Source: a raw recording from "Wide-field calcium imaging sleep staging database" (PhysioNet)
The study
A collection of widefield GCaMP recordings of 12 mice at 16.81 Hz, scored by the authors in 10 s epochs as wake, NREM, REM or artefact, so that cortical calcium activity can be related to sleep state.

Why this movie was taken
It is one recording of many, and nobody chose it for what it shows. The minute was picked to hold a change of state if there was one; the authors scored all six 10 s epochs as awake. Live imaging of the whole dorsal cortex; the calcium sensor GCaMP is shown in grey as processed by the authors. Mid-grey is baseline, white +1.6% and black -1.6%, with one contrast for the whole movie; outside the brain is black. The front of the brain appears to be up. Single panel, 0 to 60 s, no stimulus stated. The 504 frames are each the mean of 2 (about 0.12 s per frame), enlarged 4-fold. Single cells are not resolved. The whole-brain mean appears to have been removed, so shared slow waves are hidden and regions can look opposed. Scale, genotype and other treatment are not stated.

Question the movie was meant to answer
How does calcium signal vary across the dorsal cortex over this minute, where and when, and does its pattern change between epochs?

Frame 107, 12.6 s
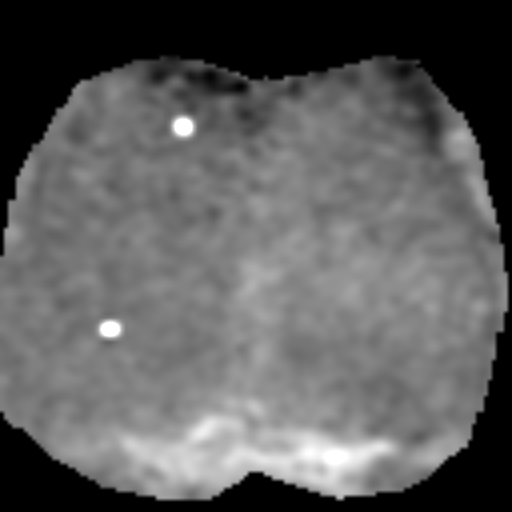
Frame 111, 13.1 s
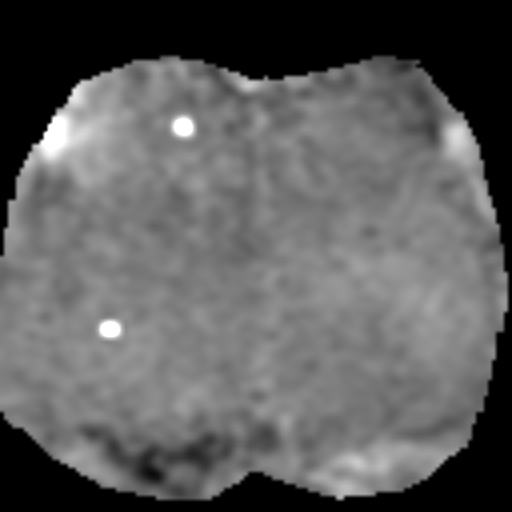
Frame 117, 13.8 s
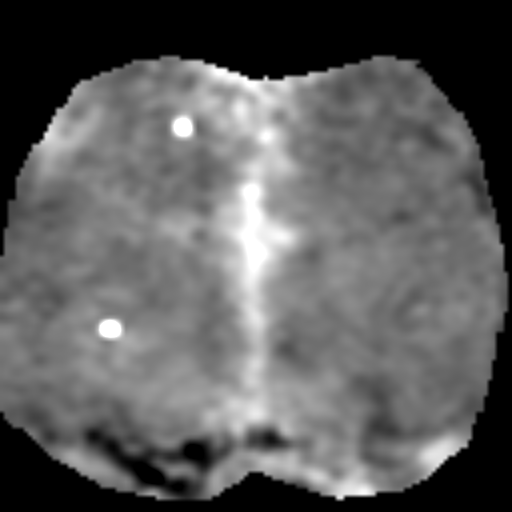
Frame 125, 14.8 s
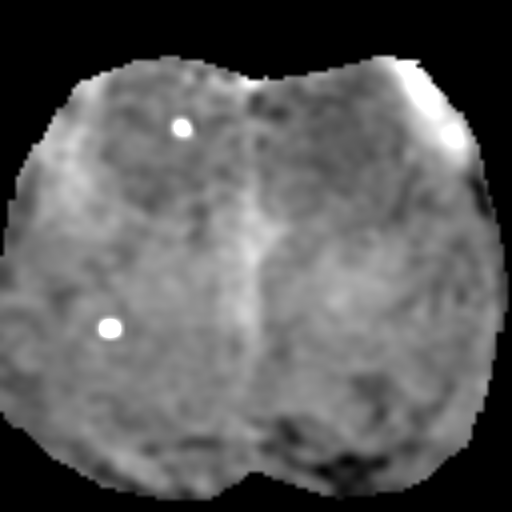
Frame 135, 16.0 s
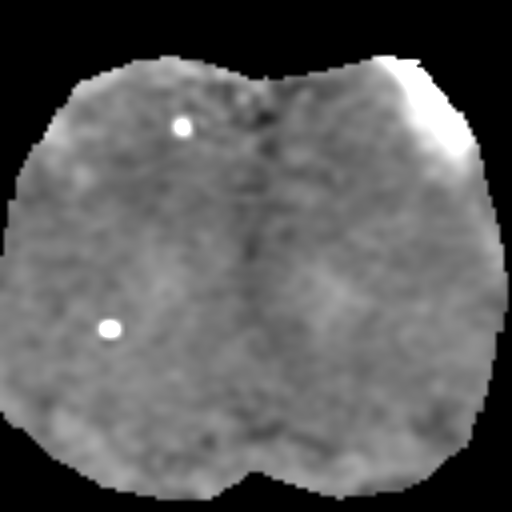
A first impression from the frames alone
Three jolts share a dark-bright-dark triplet, with a smooth bright phase and vessel-shaped dark phases. Seen: near 12.5-12.8, 20.3-20.5 and 27.3-27.6 s the posterior band goes dark, bright, dark in about three frames. The notes call the bright band broad and smooth at 27.4 s, whereas the dark phases at 27.3 and 27.6 s trace branching vessels. Inference: a damped oscillation of the brain, or temporal filter ringing around a one-sample spike, could give such a triplet. Ringing would make the first dark lobe acausal, so it would not mark movement onset. Simple ringing should invert one spatial pattern, so the differing shapes suggest two components, such as displacement plus a change in blood absorption.

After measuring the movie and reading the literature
Brain-edge flickers are probably movement, not filter ringing
Three times in one minute the strip along the back of this awake mouse's brain image flashed dark, bright and dark within about a third of a second; the map changes shape between flashes, so filter ringing alone cannot explain it, and a movement artefact is the likeliest cause, although movement was not recorded.

What could not be tested comes first: there is no movement record, no raw fluorescence or reflectance, and no filter description, so cause is inferred. The one possible displacement test, on fixed bright spots, was negative.

The back edge of this awake mouse's brain image, probably over the transverse sinus, goes dark, bright and dark at 12.5, 20.3 and 27.3 s. All three events are real, for example -0.64, +0.66, -0.59% in frames 230-232 against noise of 0.12%. A uniform detector finds four such events in this minute, three each in two sister movies of the same mouse, and none in its third sister or in two other mice. Their fields may not include the sinus. The reverse order occurs three times. This is a trait of one mouse's recordings, not a rule.

Could one pattern have been turned inside out by a temporal filter? The maps say no: in 10 of 10 triplets the dark and bright maps match worse than one inverted pattern with measured noise would (p 0.003-0.017), also with clipped pixels removed. Timing is weaker evidence. Ordinary low-pass filters make too small a first lobe, and only bands starting at 2-3 Hz reach the observed 0.55-0.85; the strong slow signal in these movies argues against those. Most isolated dark events lack a preceding lobe, but 2 of 7 have one. So ringing alone is unlikely, ringing on top remains possible, and whether the first dark phase marks movement onset is undecided.

The reader's second step is weaker. Smooth bright against vessel-shaped dark holds best in the first triplet and fades over 163 strong frames. Bright maps repeat well; second dark maps do not (r 0.29-0.68). Two components exist, a same-sign band and a left-right opposition, but vertical motion plus roll explains them as well as displacement plus blood.

Processing could shape this. Frames average two samples, which my filter simulations include. Global-mean removal does not create the events, which persist in band minus rest, though it leaves absolute sign uncertain. Display clipping affects dark frames. If the lab's earlier rig was used, sequential lighting and division by reflectance (PMC5648115) could turn a damped shake into a triplet in 3-11% of simulations, but never a smooth single change.

Jolts accompany midline and brain-edge changes in all four movies of this mouse, so a movement artefact fits best. Motion and vessel occlusion are known contaminants. What is left as new is small: evidence that these flickers are not one filtered pattern.

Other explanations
1. Filter ringing of one pattern (about 3% as sole cause). Spatial evidence against it: 10 of 10 Ms11 triplets fail the single-pattern test. Temporal evidence is weaker: low-pass filters first tested give pre-lobes of at most 0.16 and a 0.4-4 Hz band-pass 0.24, below the observed 0.55-0.85, but band-passes starting at 2-3 Hz do give matching lobes. Those are hard to square with the dominant power below 0.5 Hz in all six movies. Of 7 isolated dark troughs, 5 have no opposite pre-lobe; fc7 frame 432 (-0.43) and fc4 frame 150 (-0.74) do. Ringing on top of movement is not excluded.
2. Timing mismatch of sequentially lit channels (about 10% alone; possible contributor). Simulated smooth change: 0 of 2,000 triplets per filter; damped oscillation: 3-11%. The rig is inferred from PMC5648115.
3. Displacement plus separate blood absorption, the reader's version (about 25%, within the 70%). Consistent, untested; up-down motion plus left-right roll fits equally.
4. Neural calcium (about 2%): sign flips in 0.12 s, vessel-shaped, parietal patch largely quiet.
5. Display clipping: cannot explain the main result, since clipped pixels were left out; may exaggerate the vessel look of dark frames.
6. Global-mean removal: may shift absolute sign by about the 0.1% seen elsewhere, but band-minus-rest gives the same events.

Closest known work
Nearest opened: PMC5648115 (passages). Same lab, 16.8 Hz per channel, 128x128 pixels; names motion and cardiac pulsation as global variance to regress, and residual 4 and 8 Hz peaks as aliasing, respiration or heartbeat. Left over: a localised posterior jolt with changing map in one mouse, not described in passages read.
PMC12119086 (passages): about 1% false GFP signals from vessel occlusion; locomotion onset, chewing and licking move the brain in the skull; superior sagittal sinus as occluder. Differs: two-photon, slower, no posterior triplet.
PMC10375832 (not opened; search abstract): behaviour-related brain movement relative to the skull disturbs recordings.

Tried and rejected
Spot displacement as a shake meter: negative, spots partly clipped. Smooth-bright/fine-dark as a rule: fails over 163 frames. A shared bright-specific residual: weak and variable, r 0.10-0.62. 'No filter can make such lobes': wrong, 2-3 Hz high-passed bands can. Dark phase always inverse-like: wrong, 2 of 10 Ms11 triplets (fc4 frames 40, 311) have positive dark-bright r. Smooth change plus channel lag: no triplets. Weak second-dark agreement, 0.29-0.68.

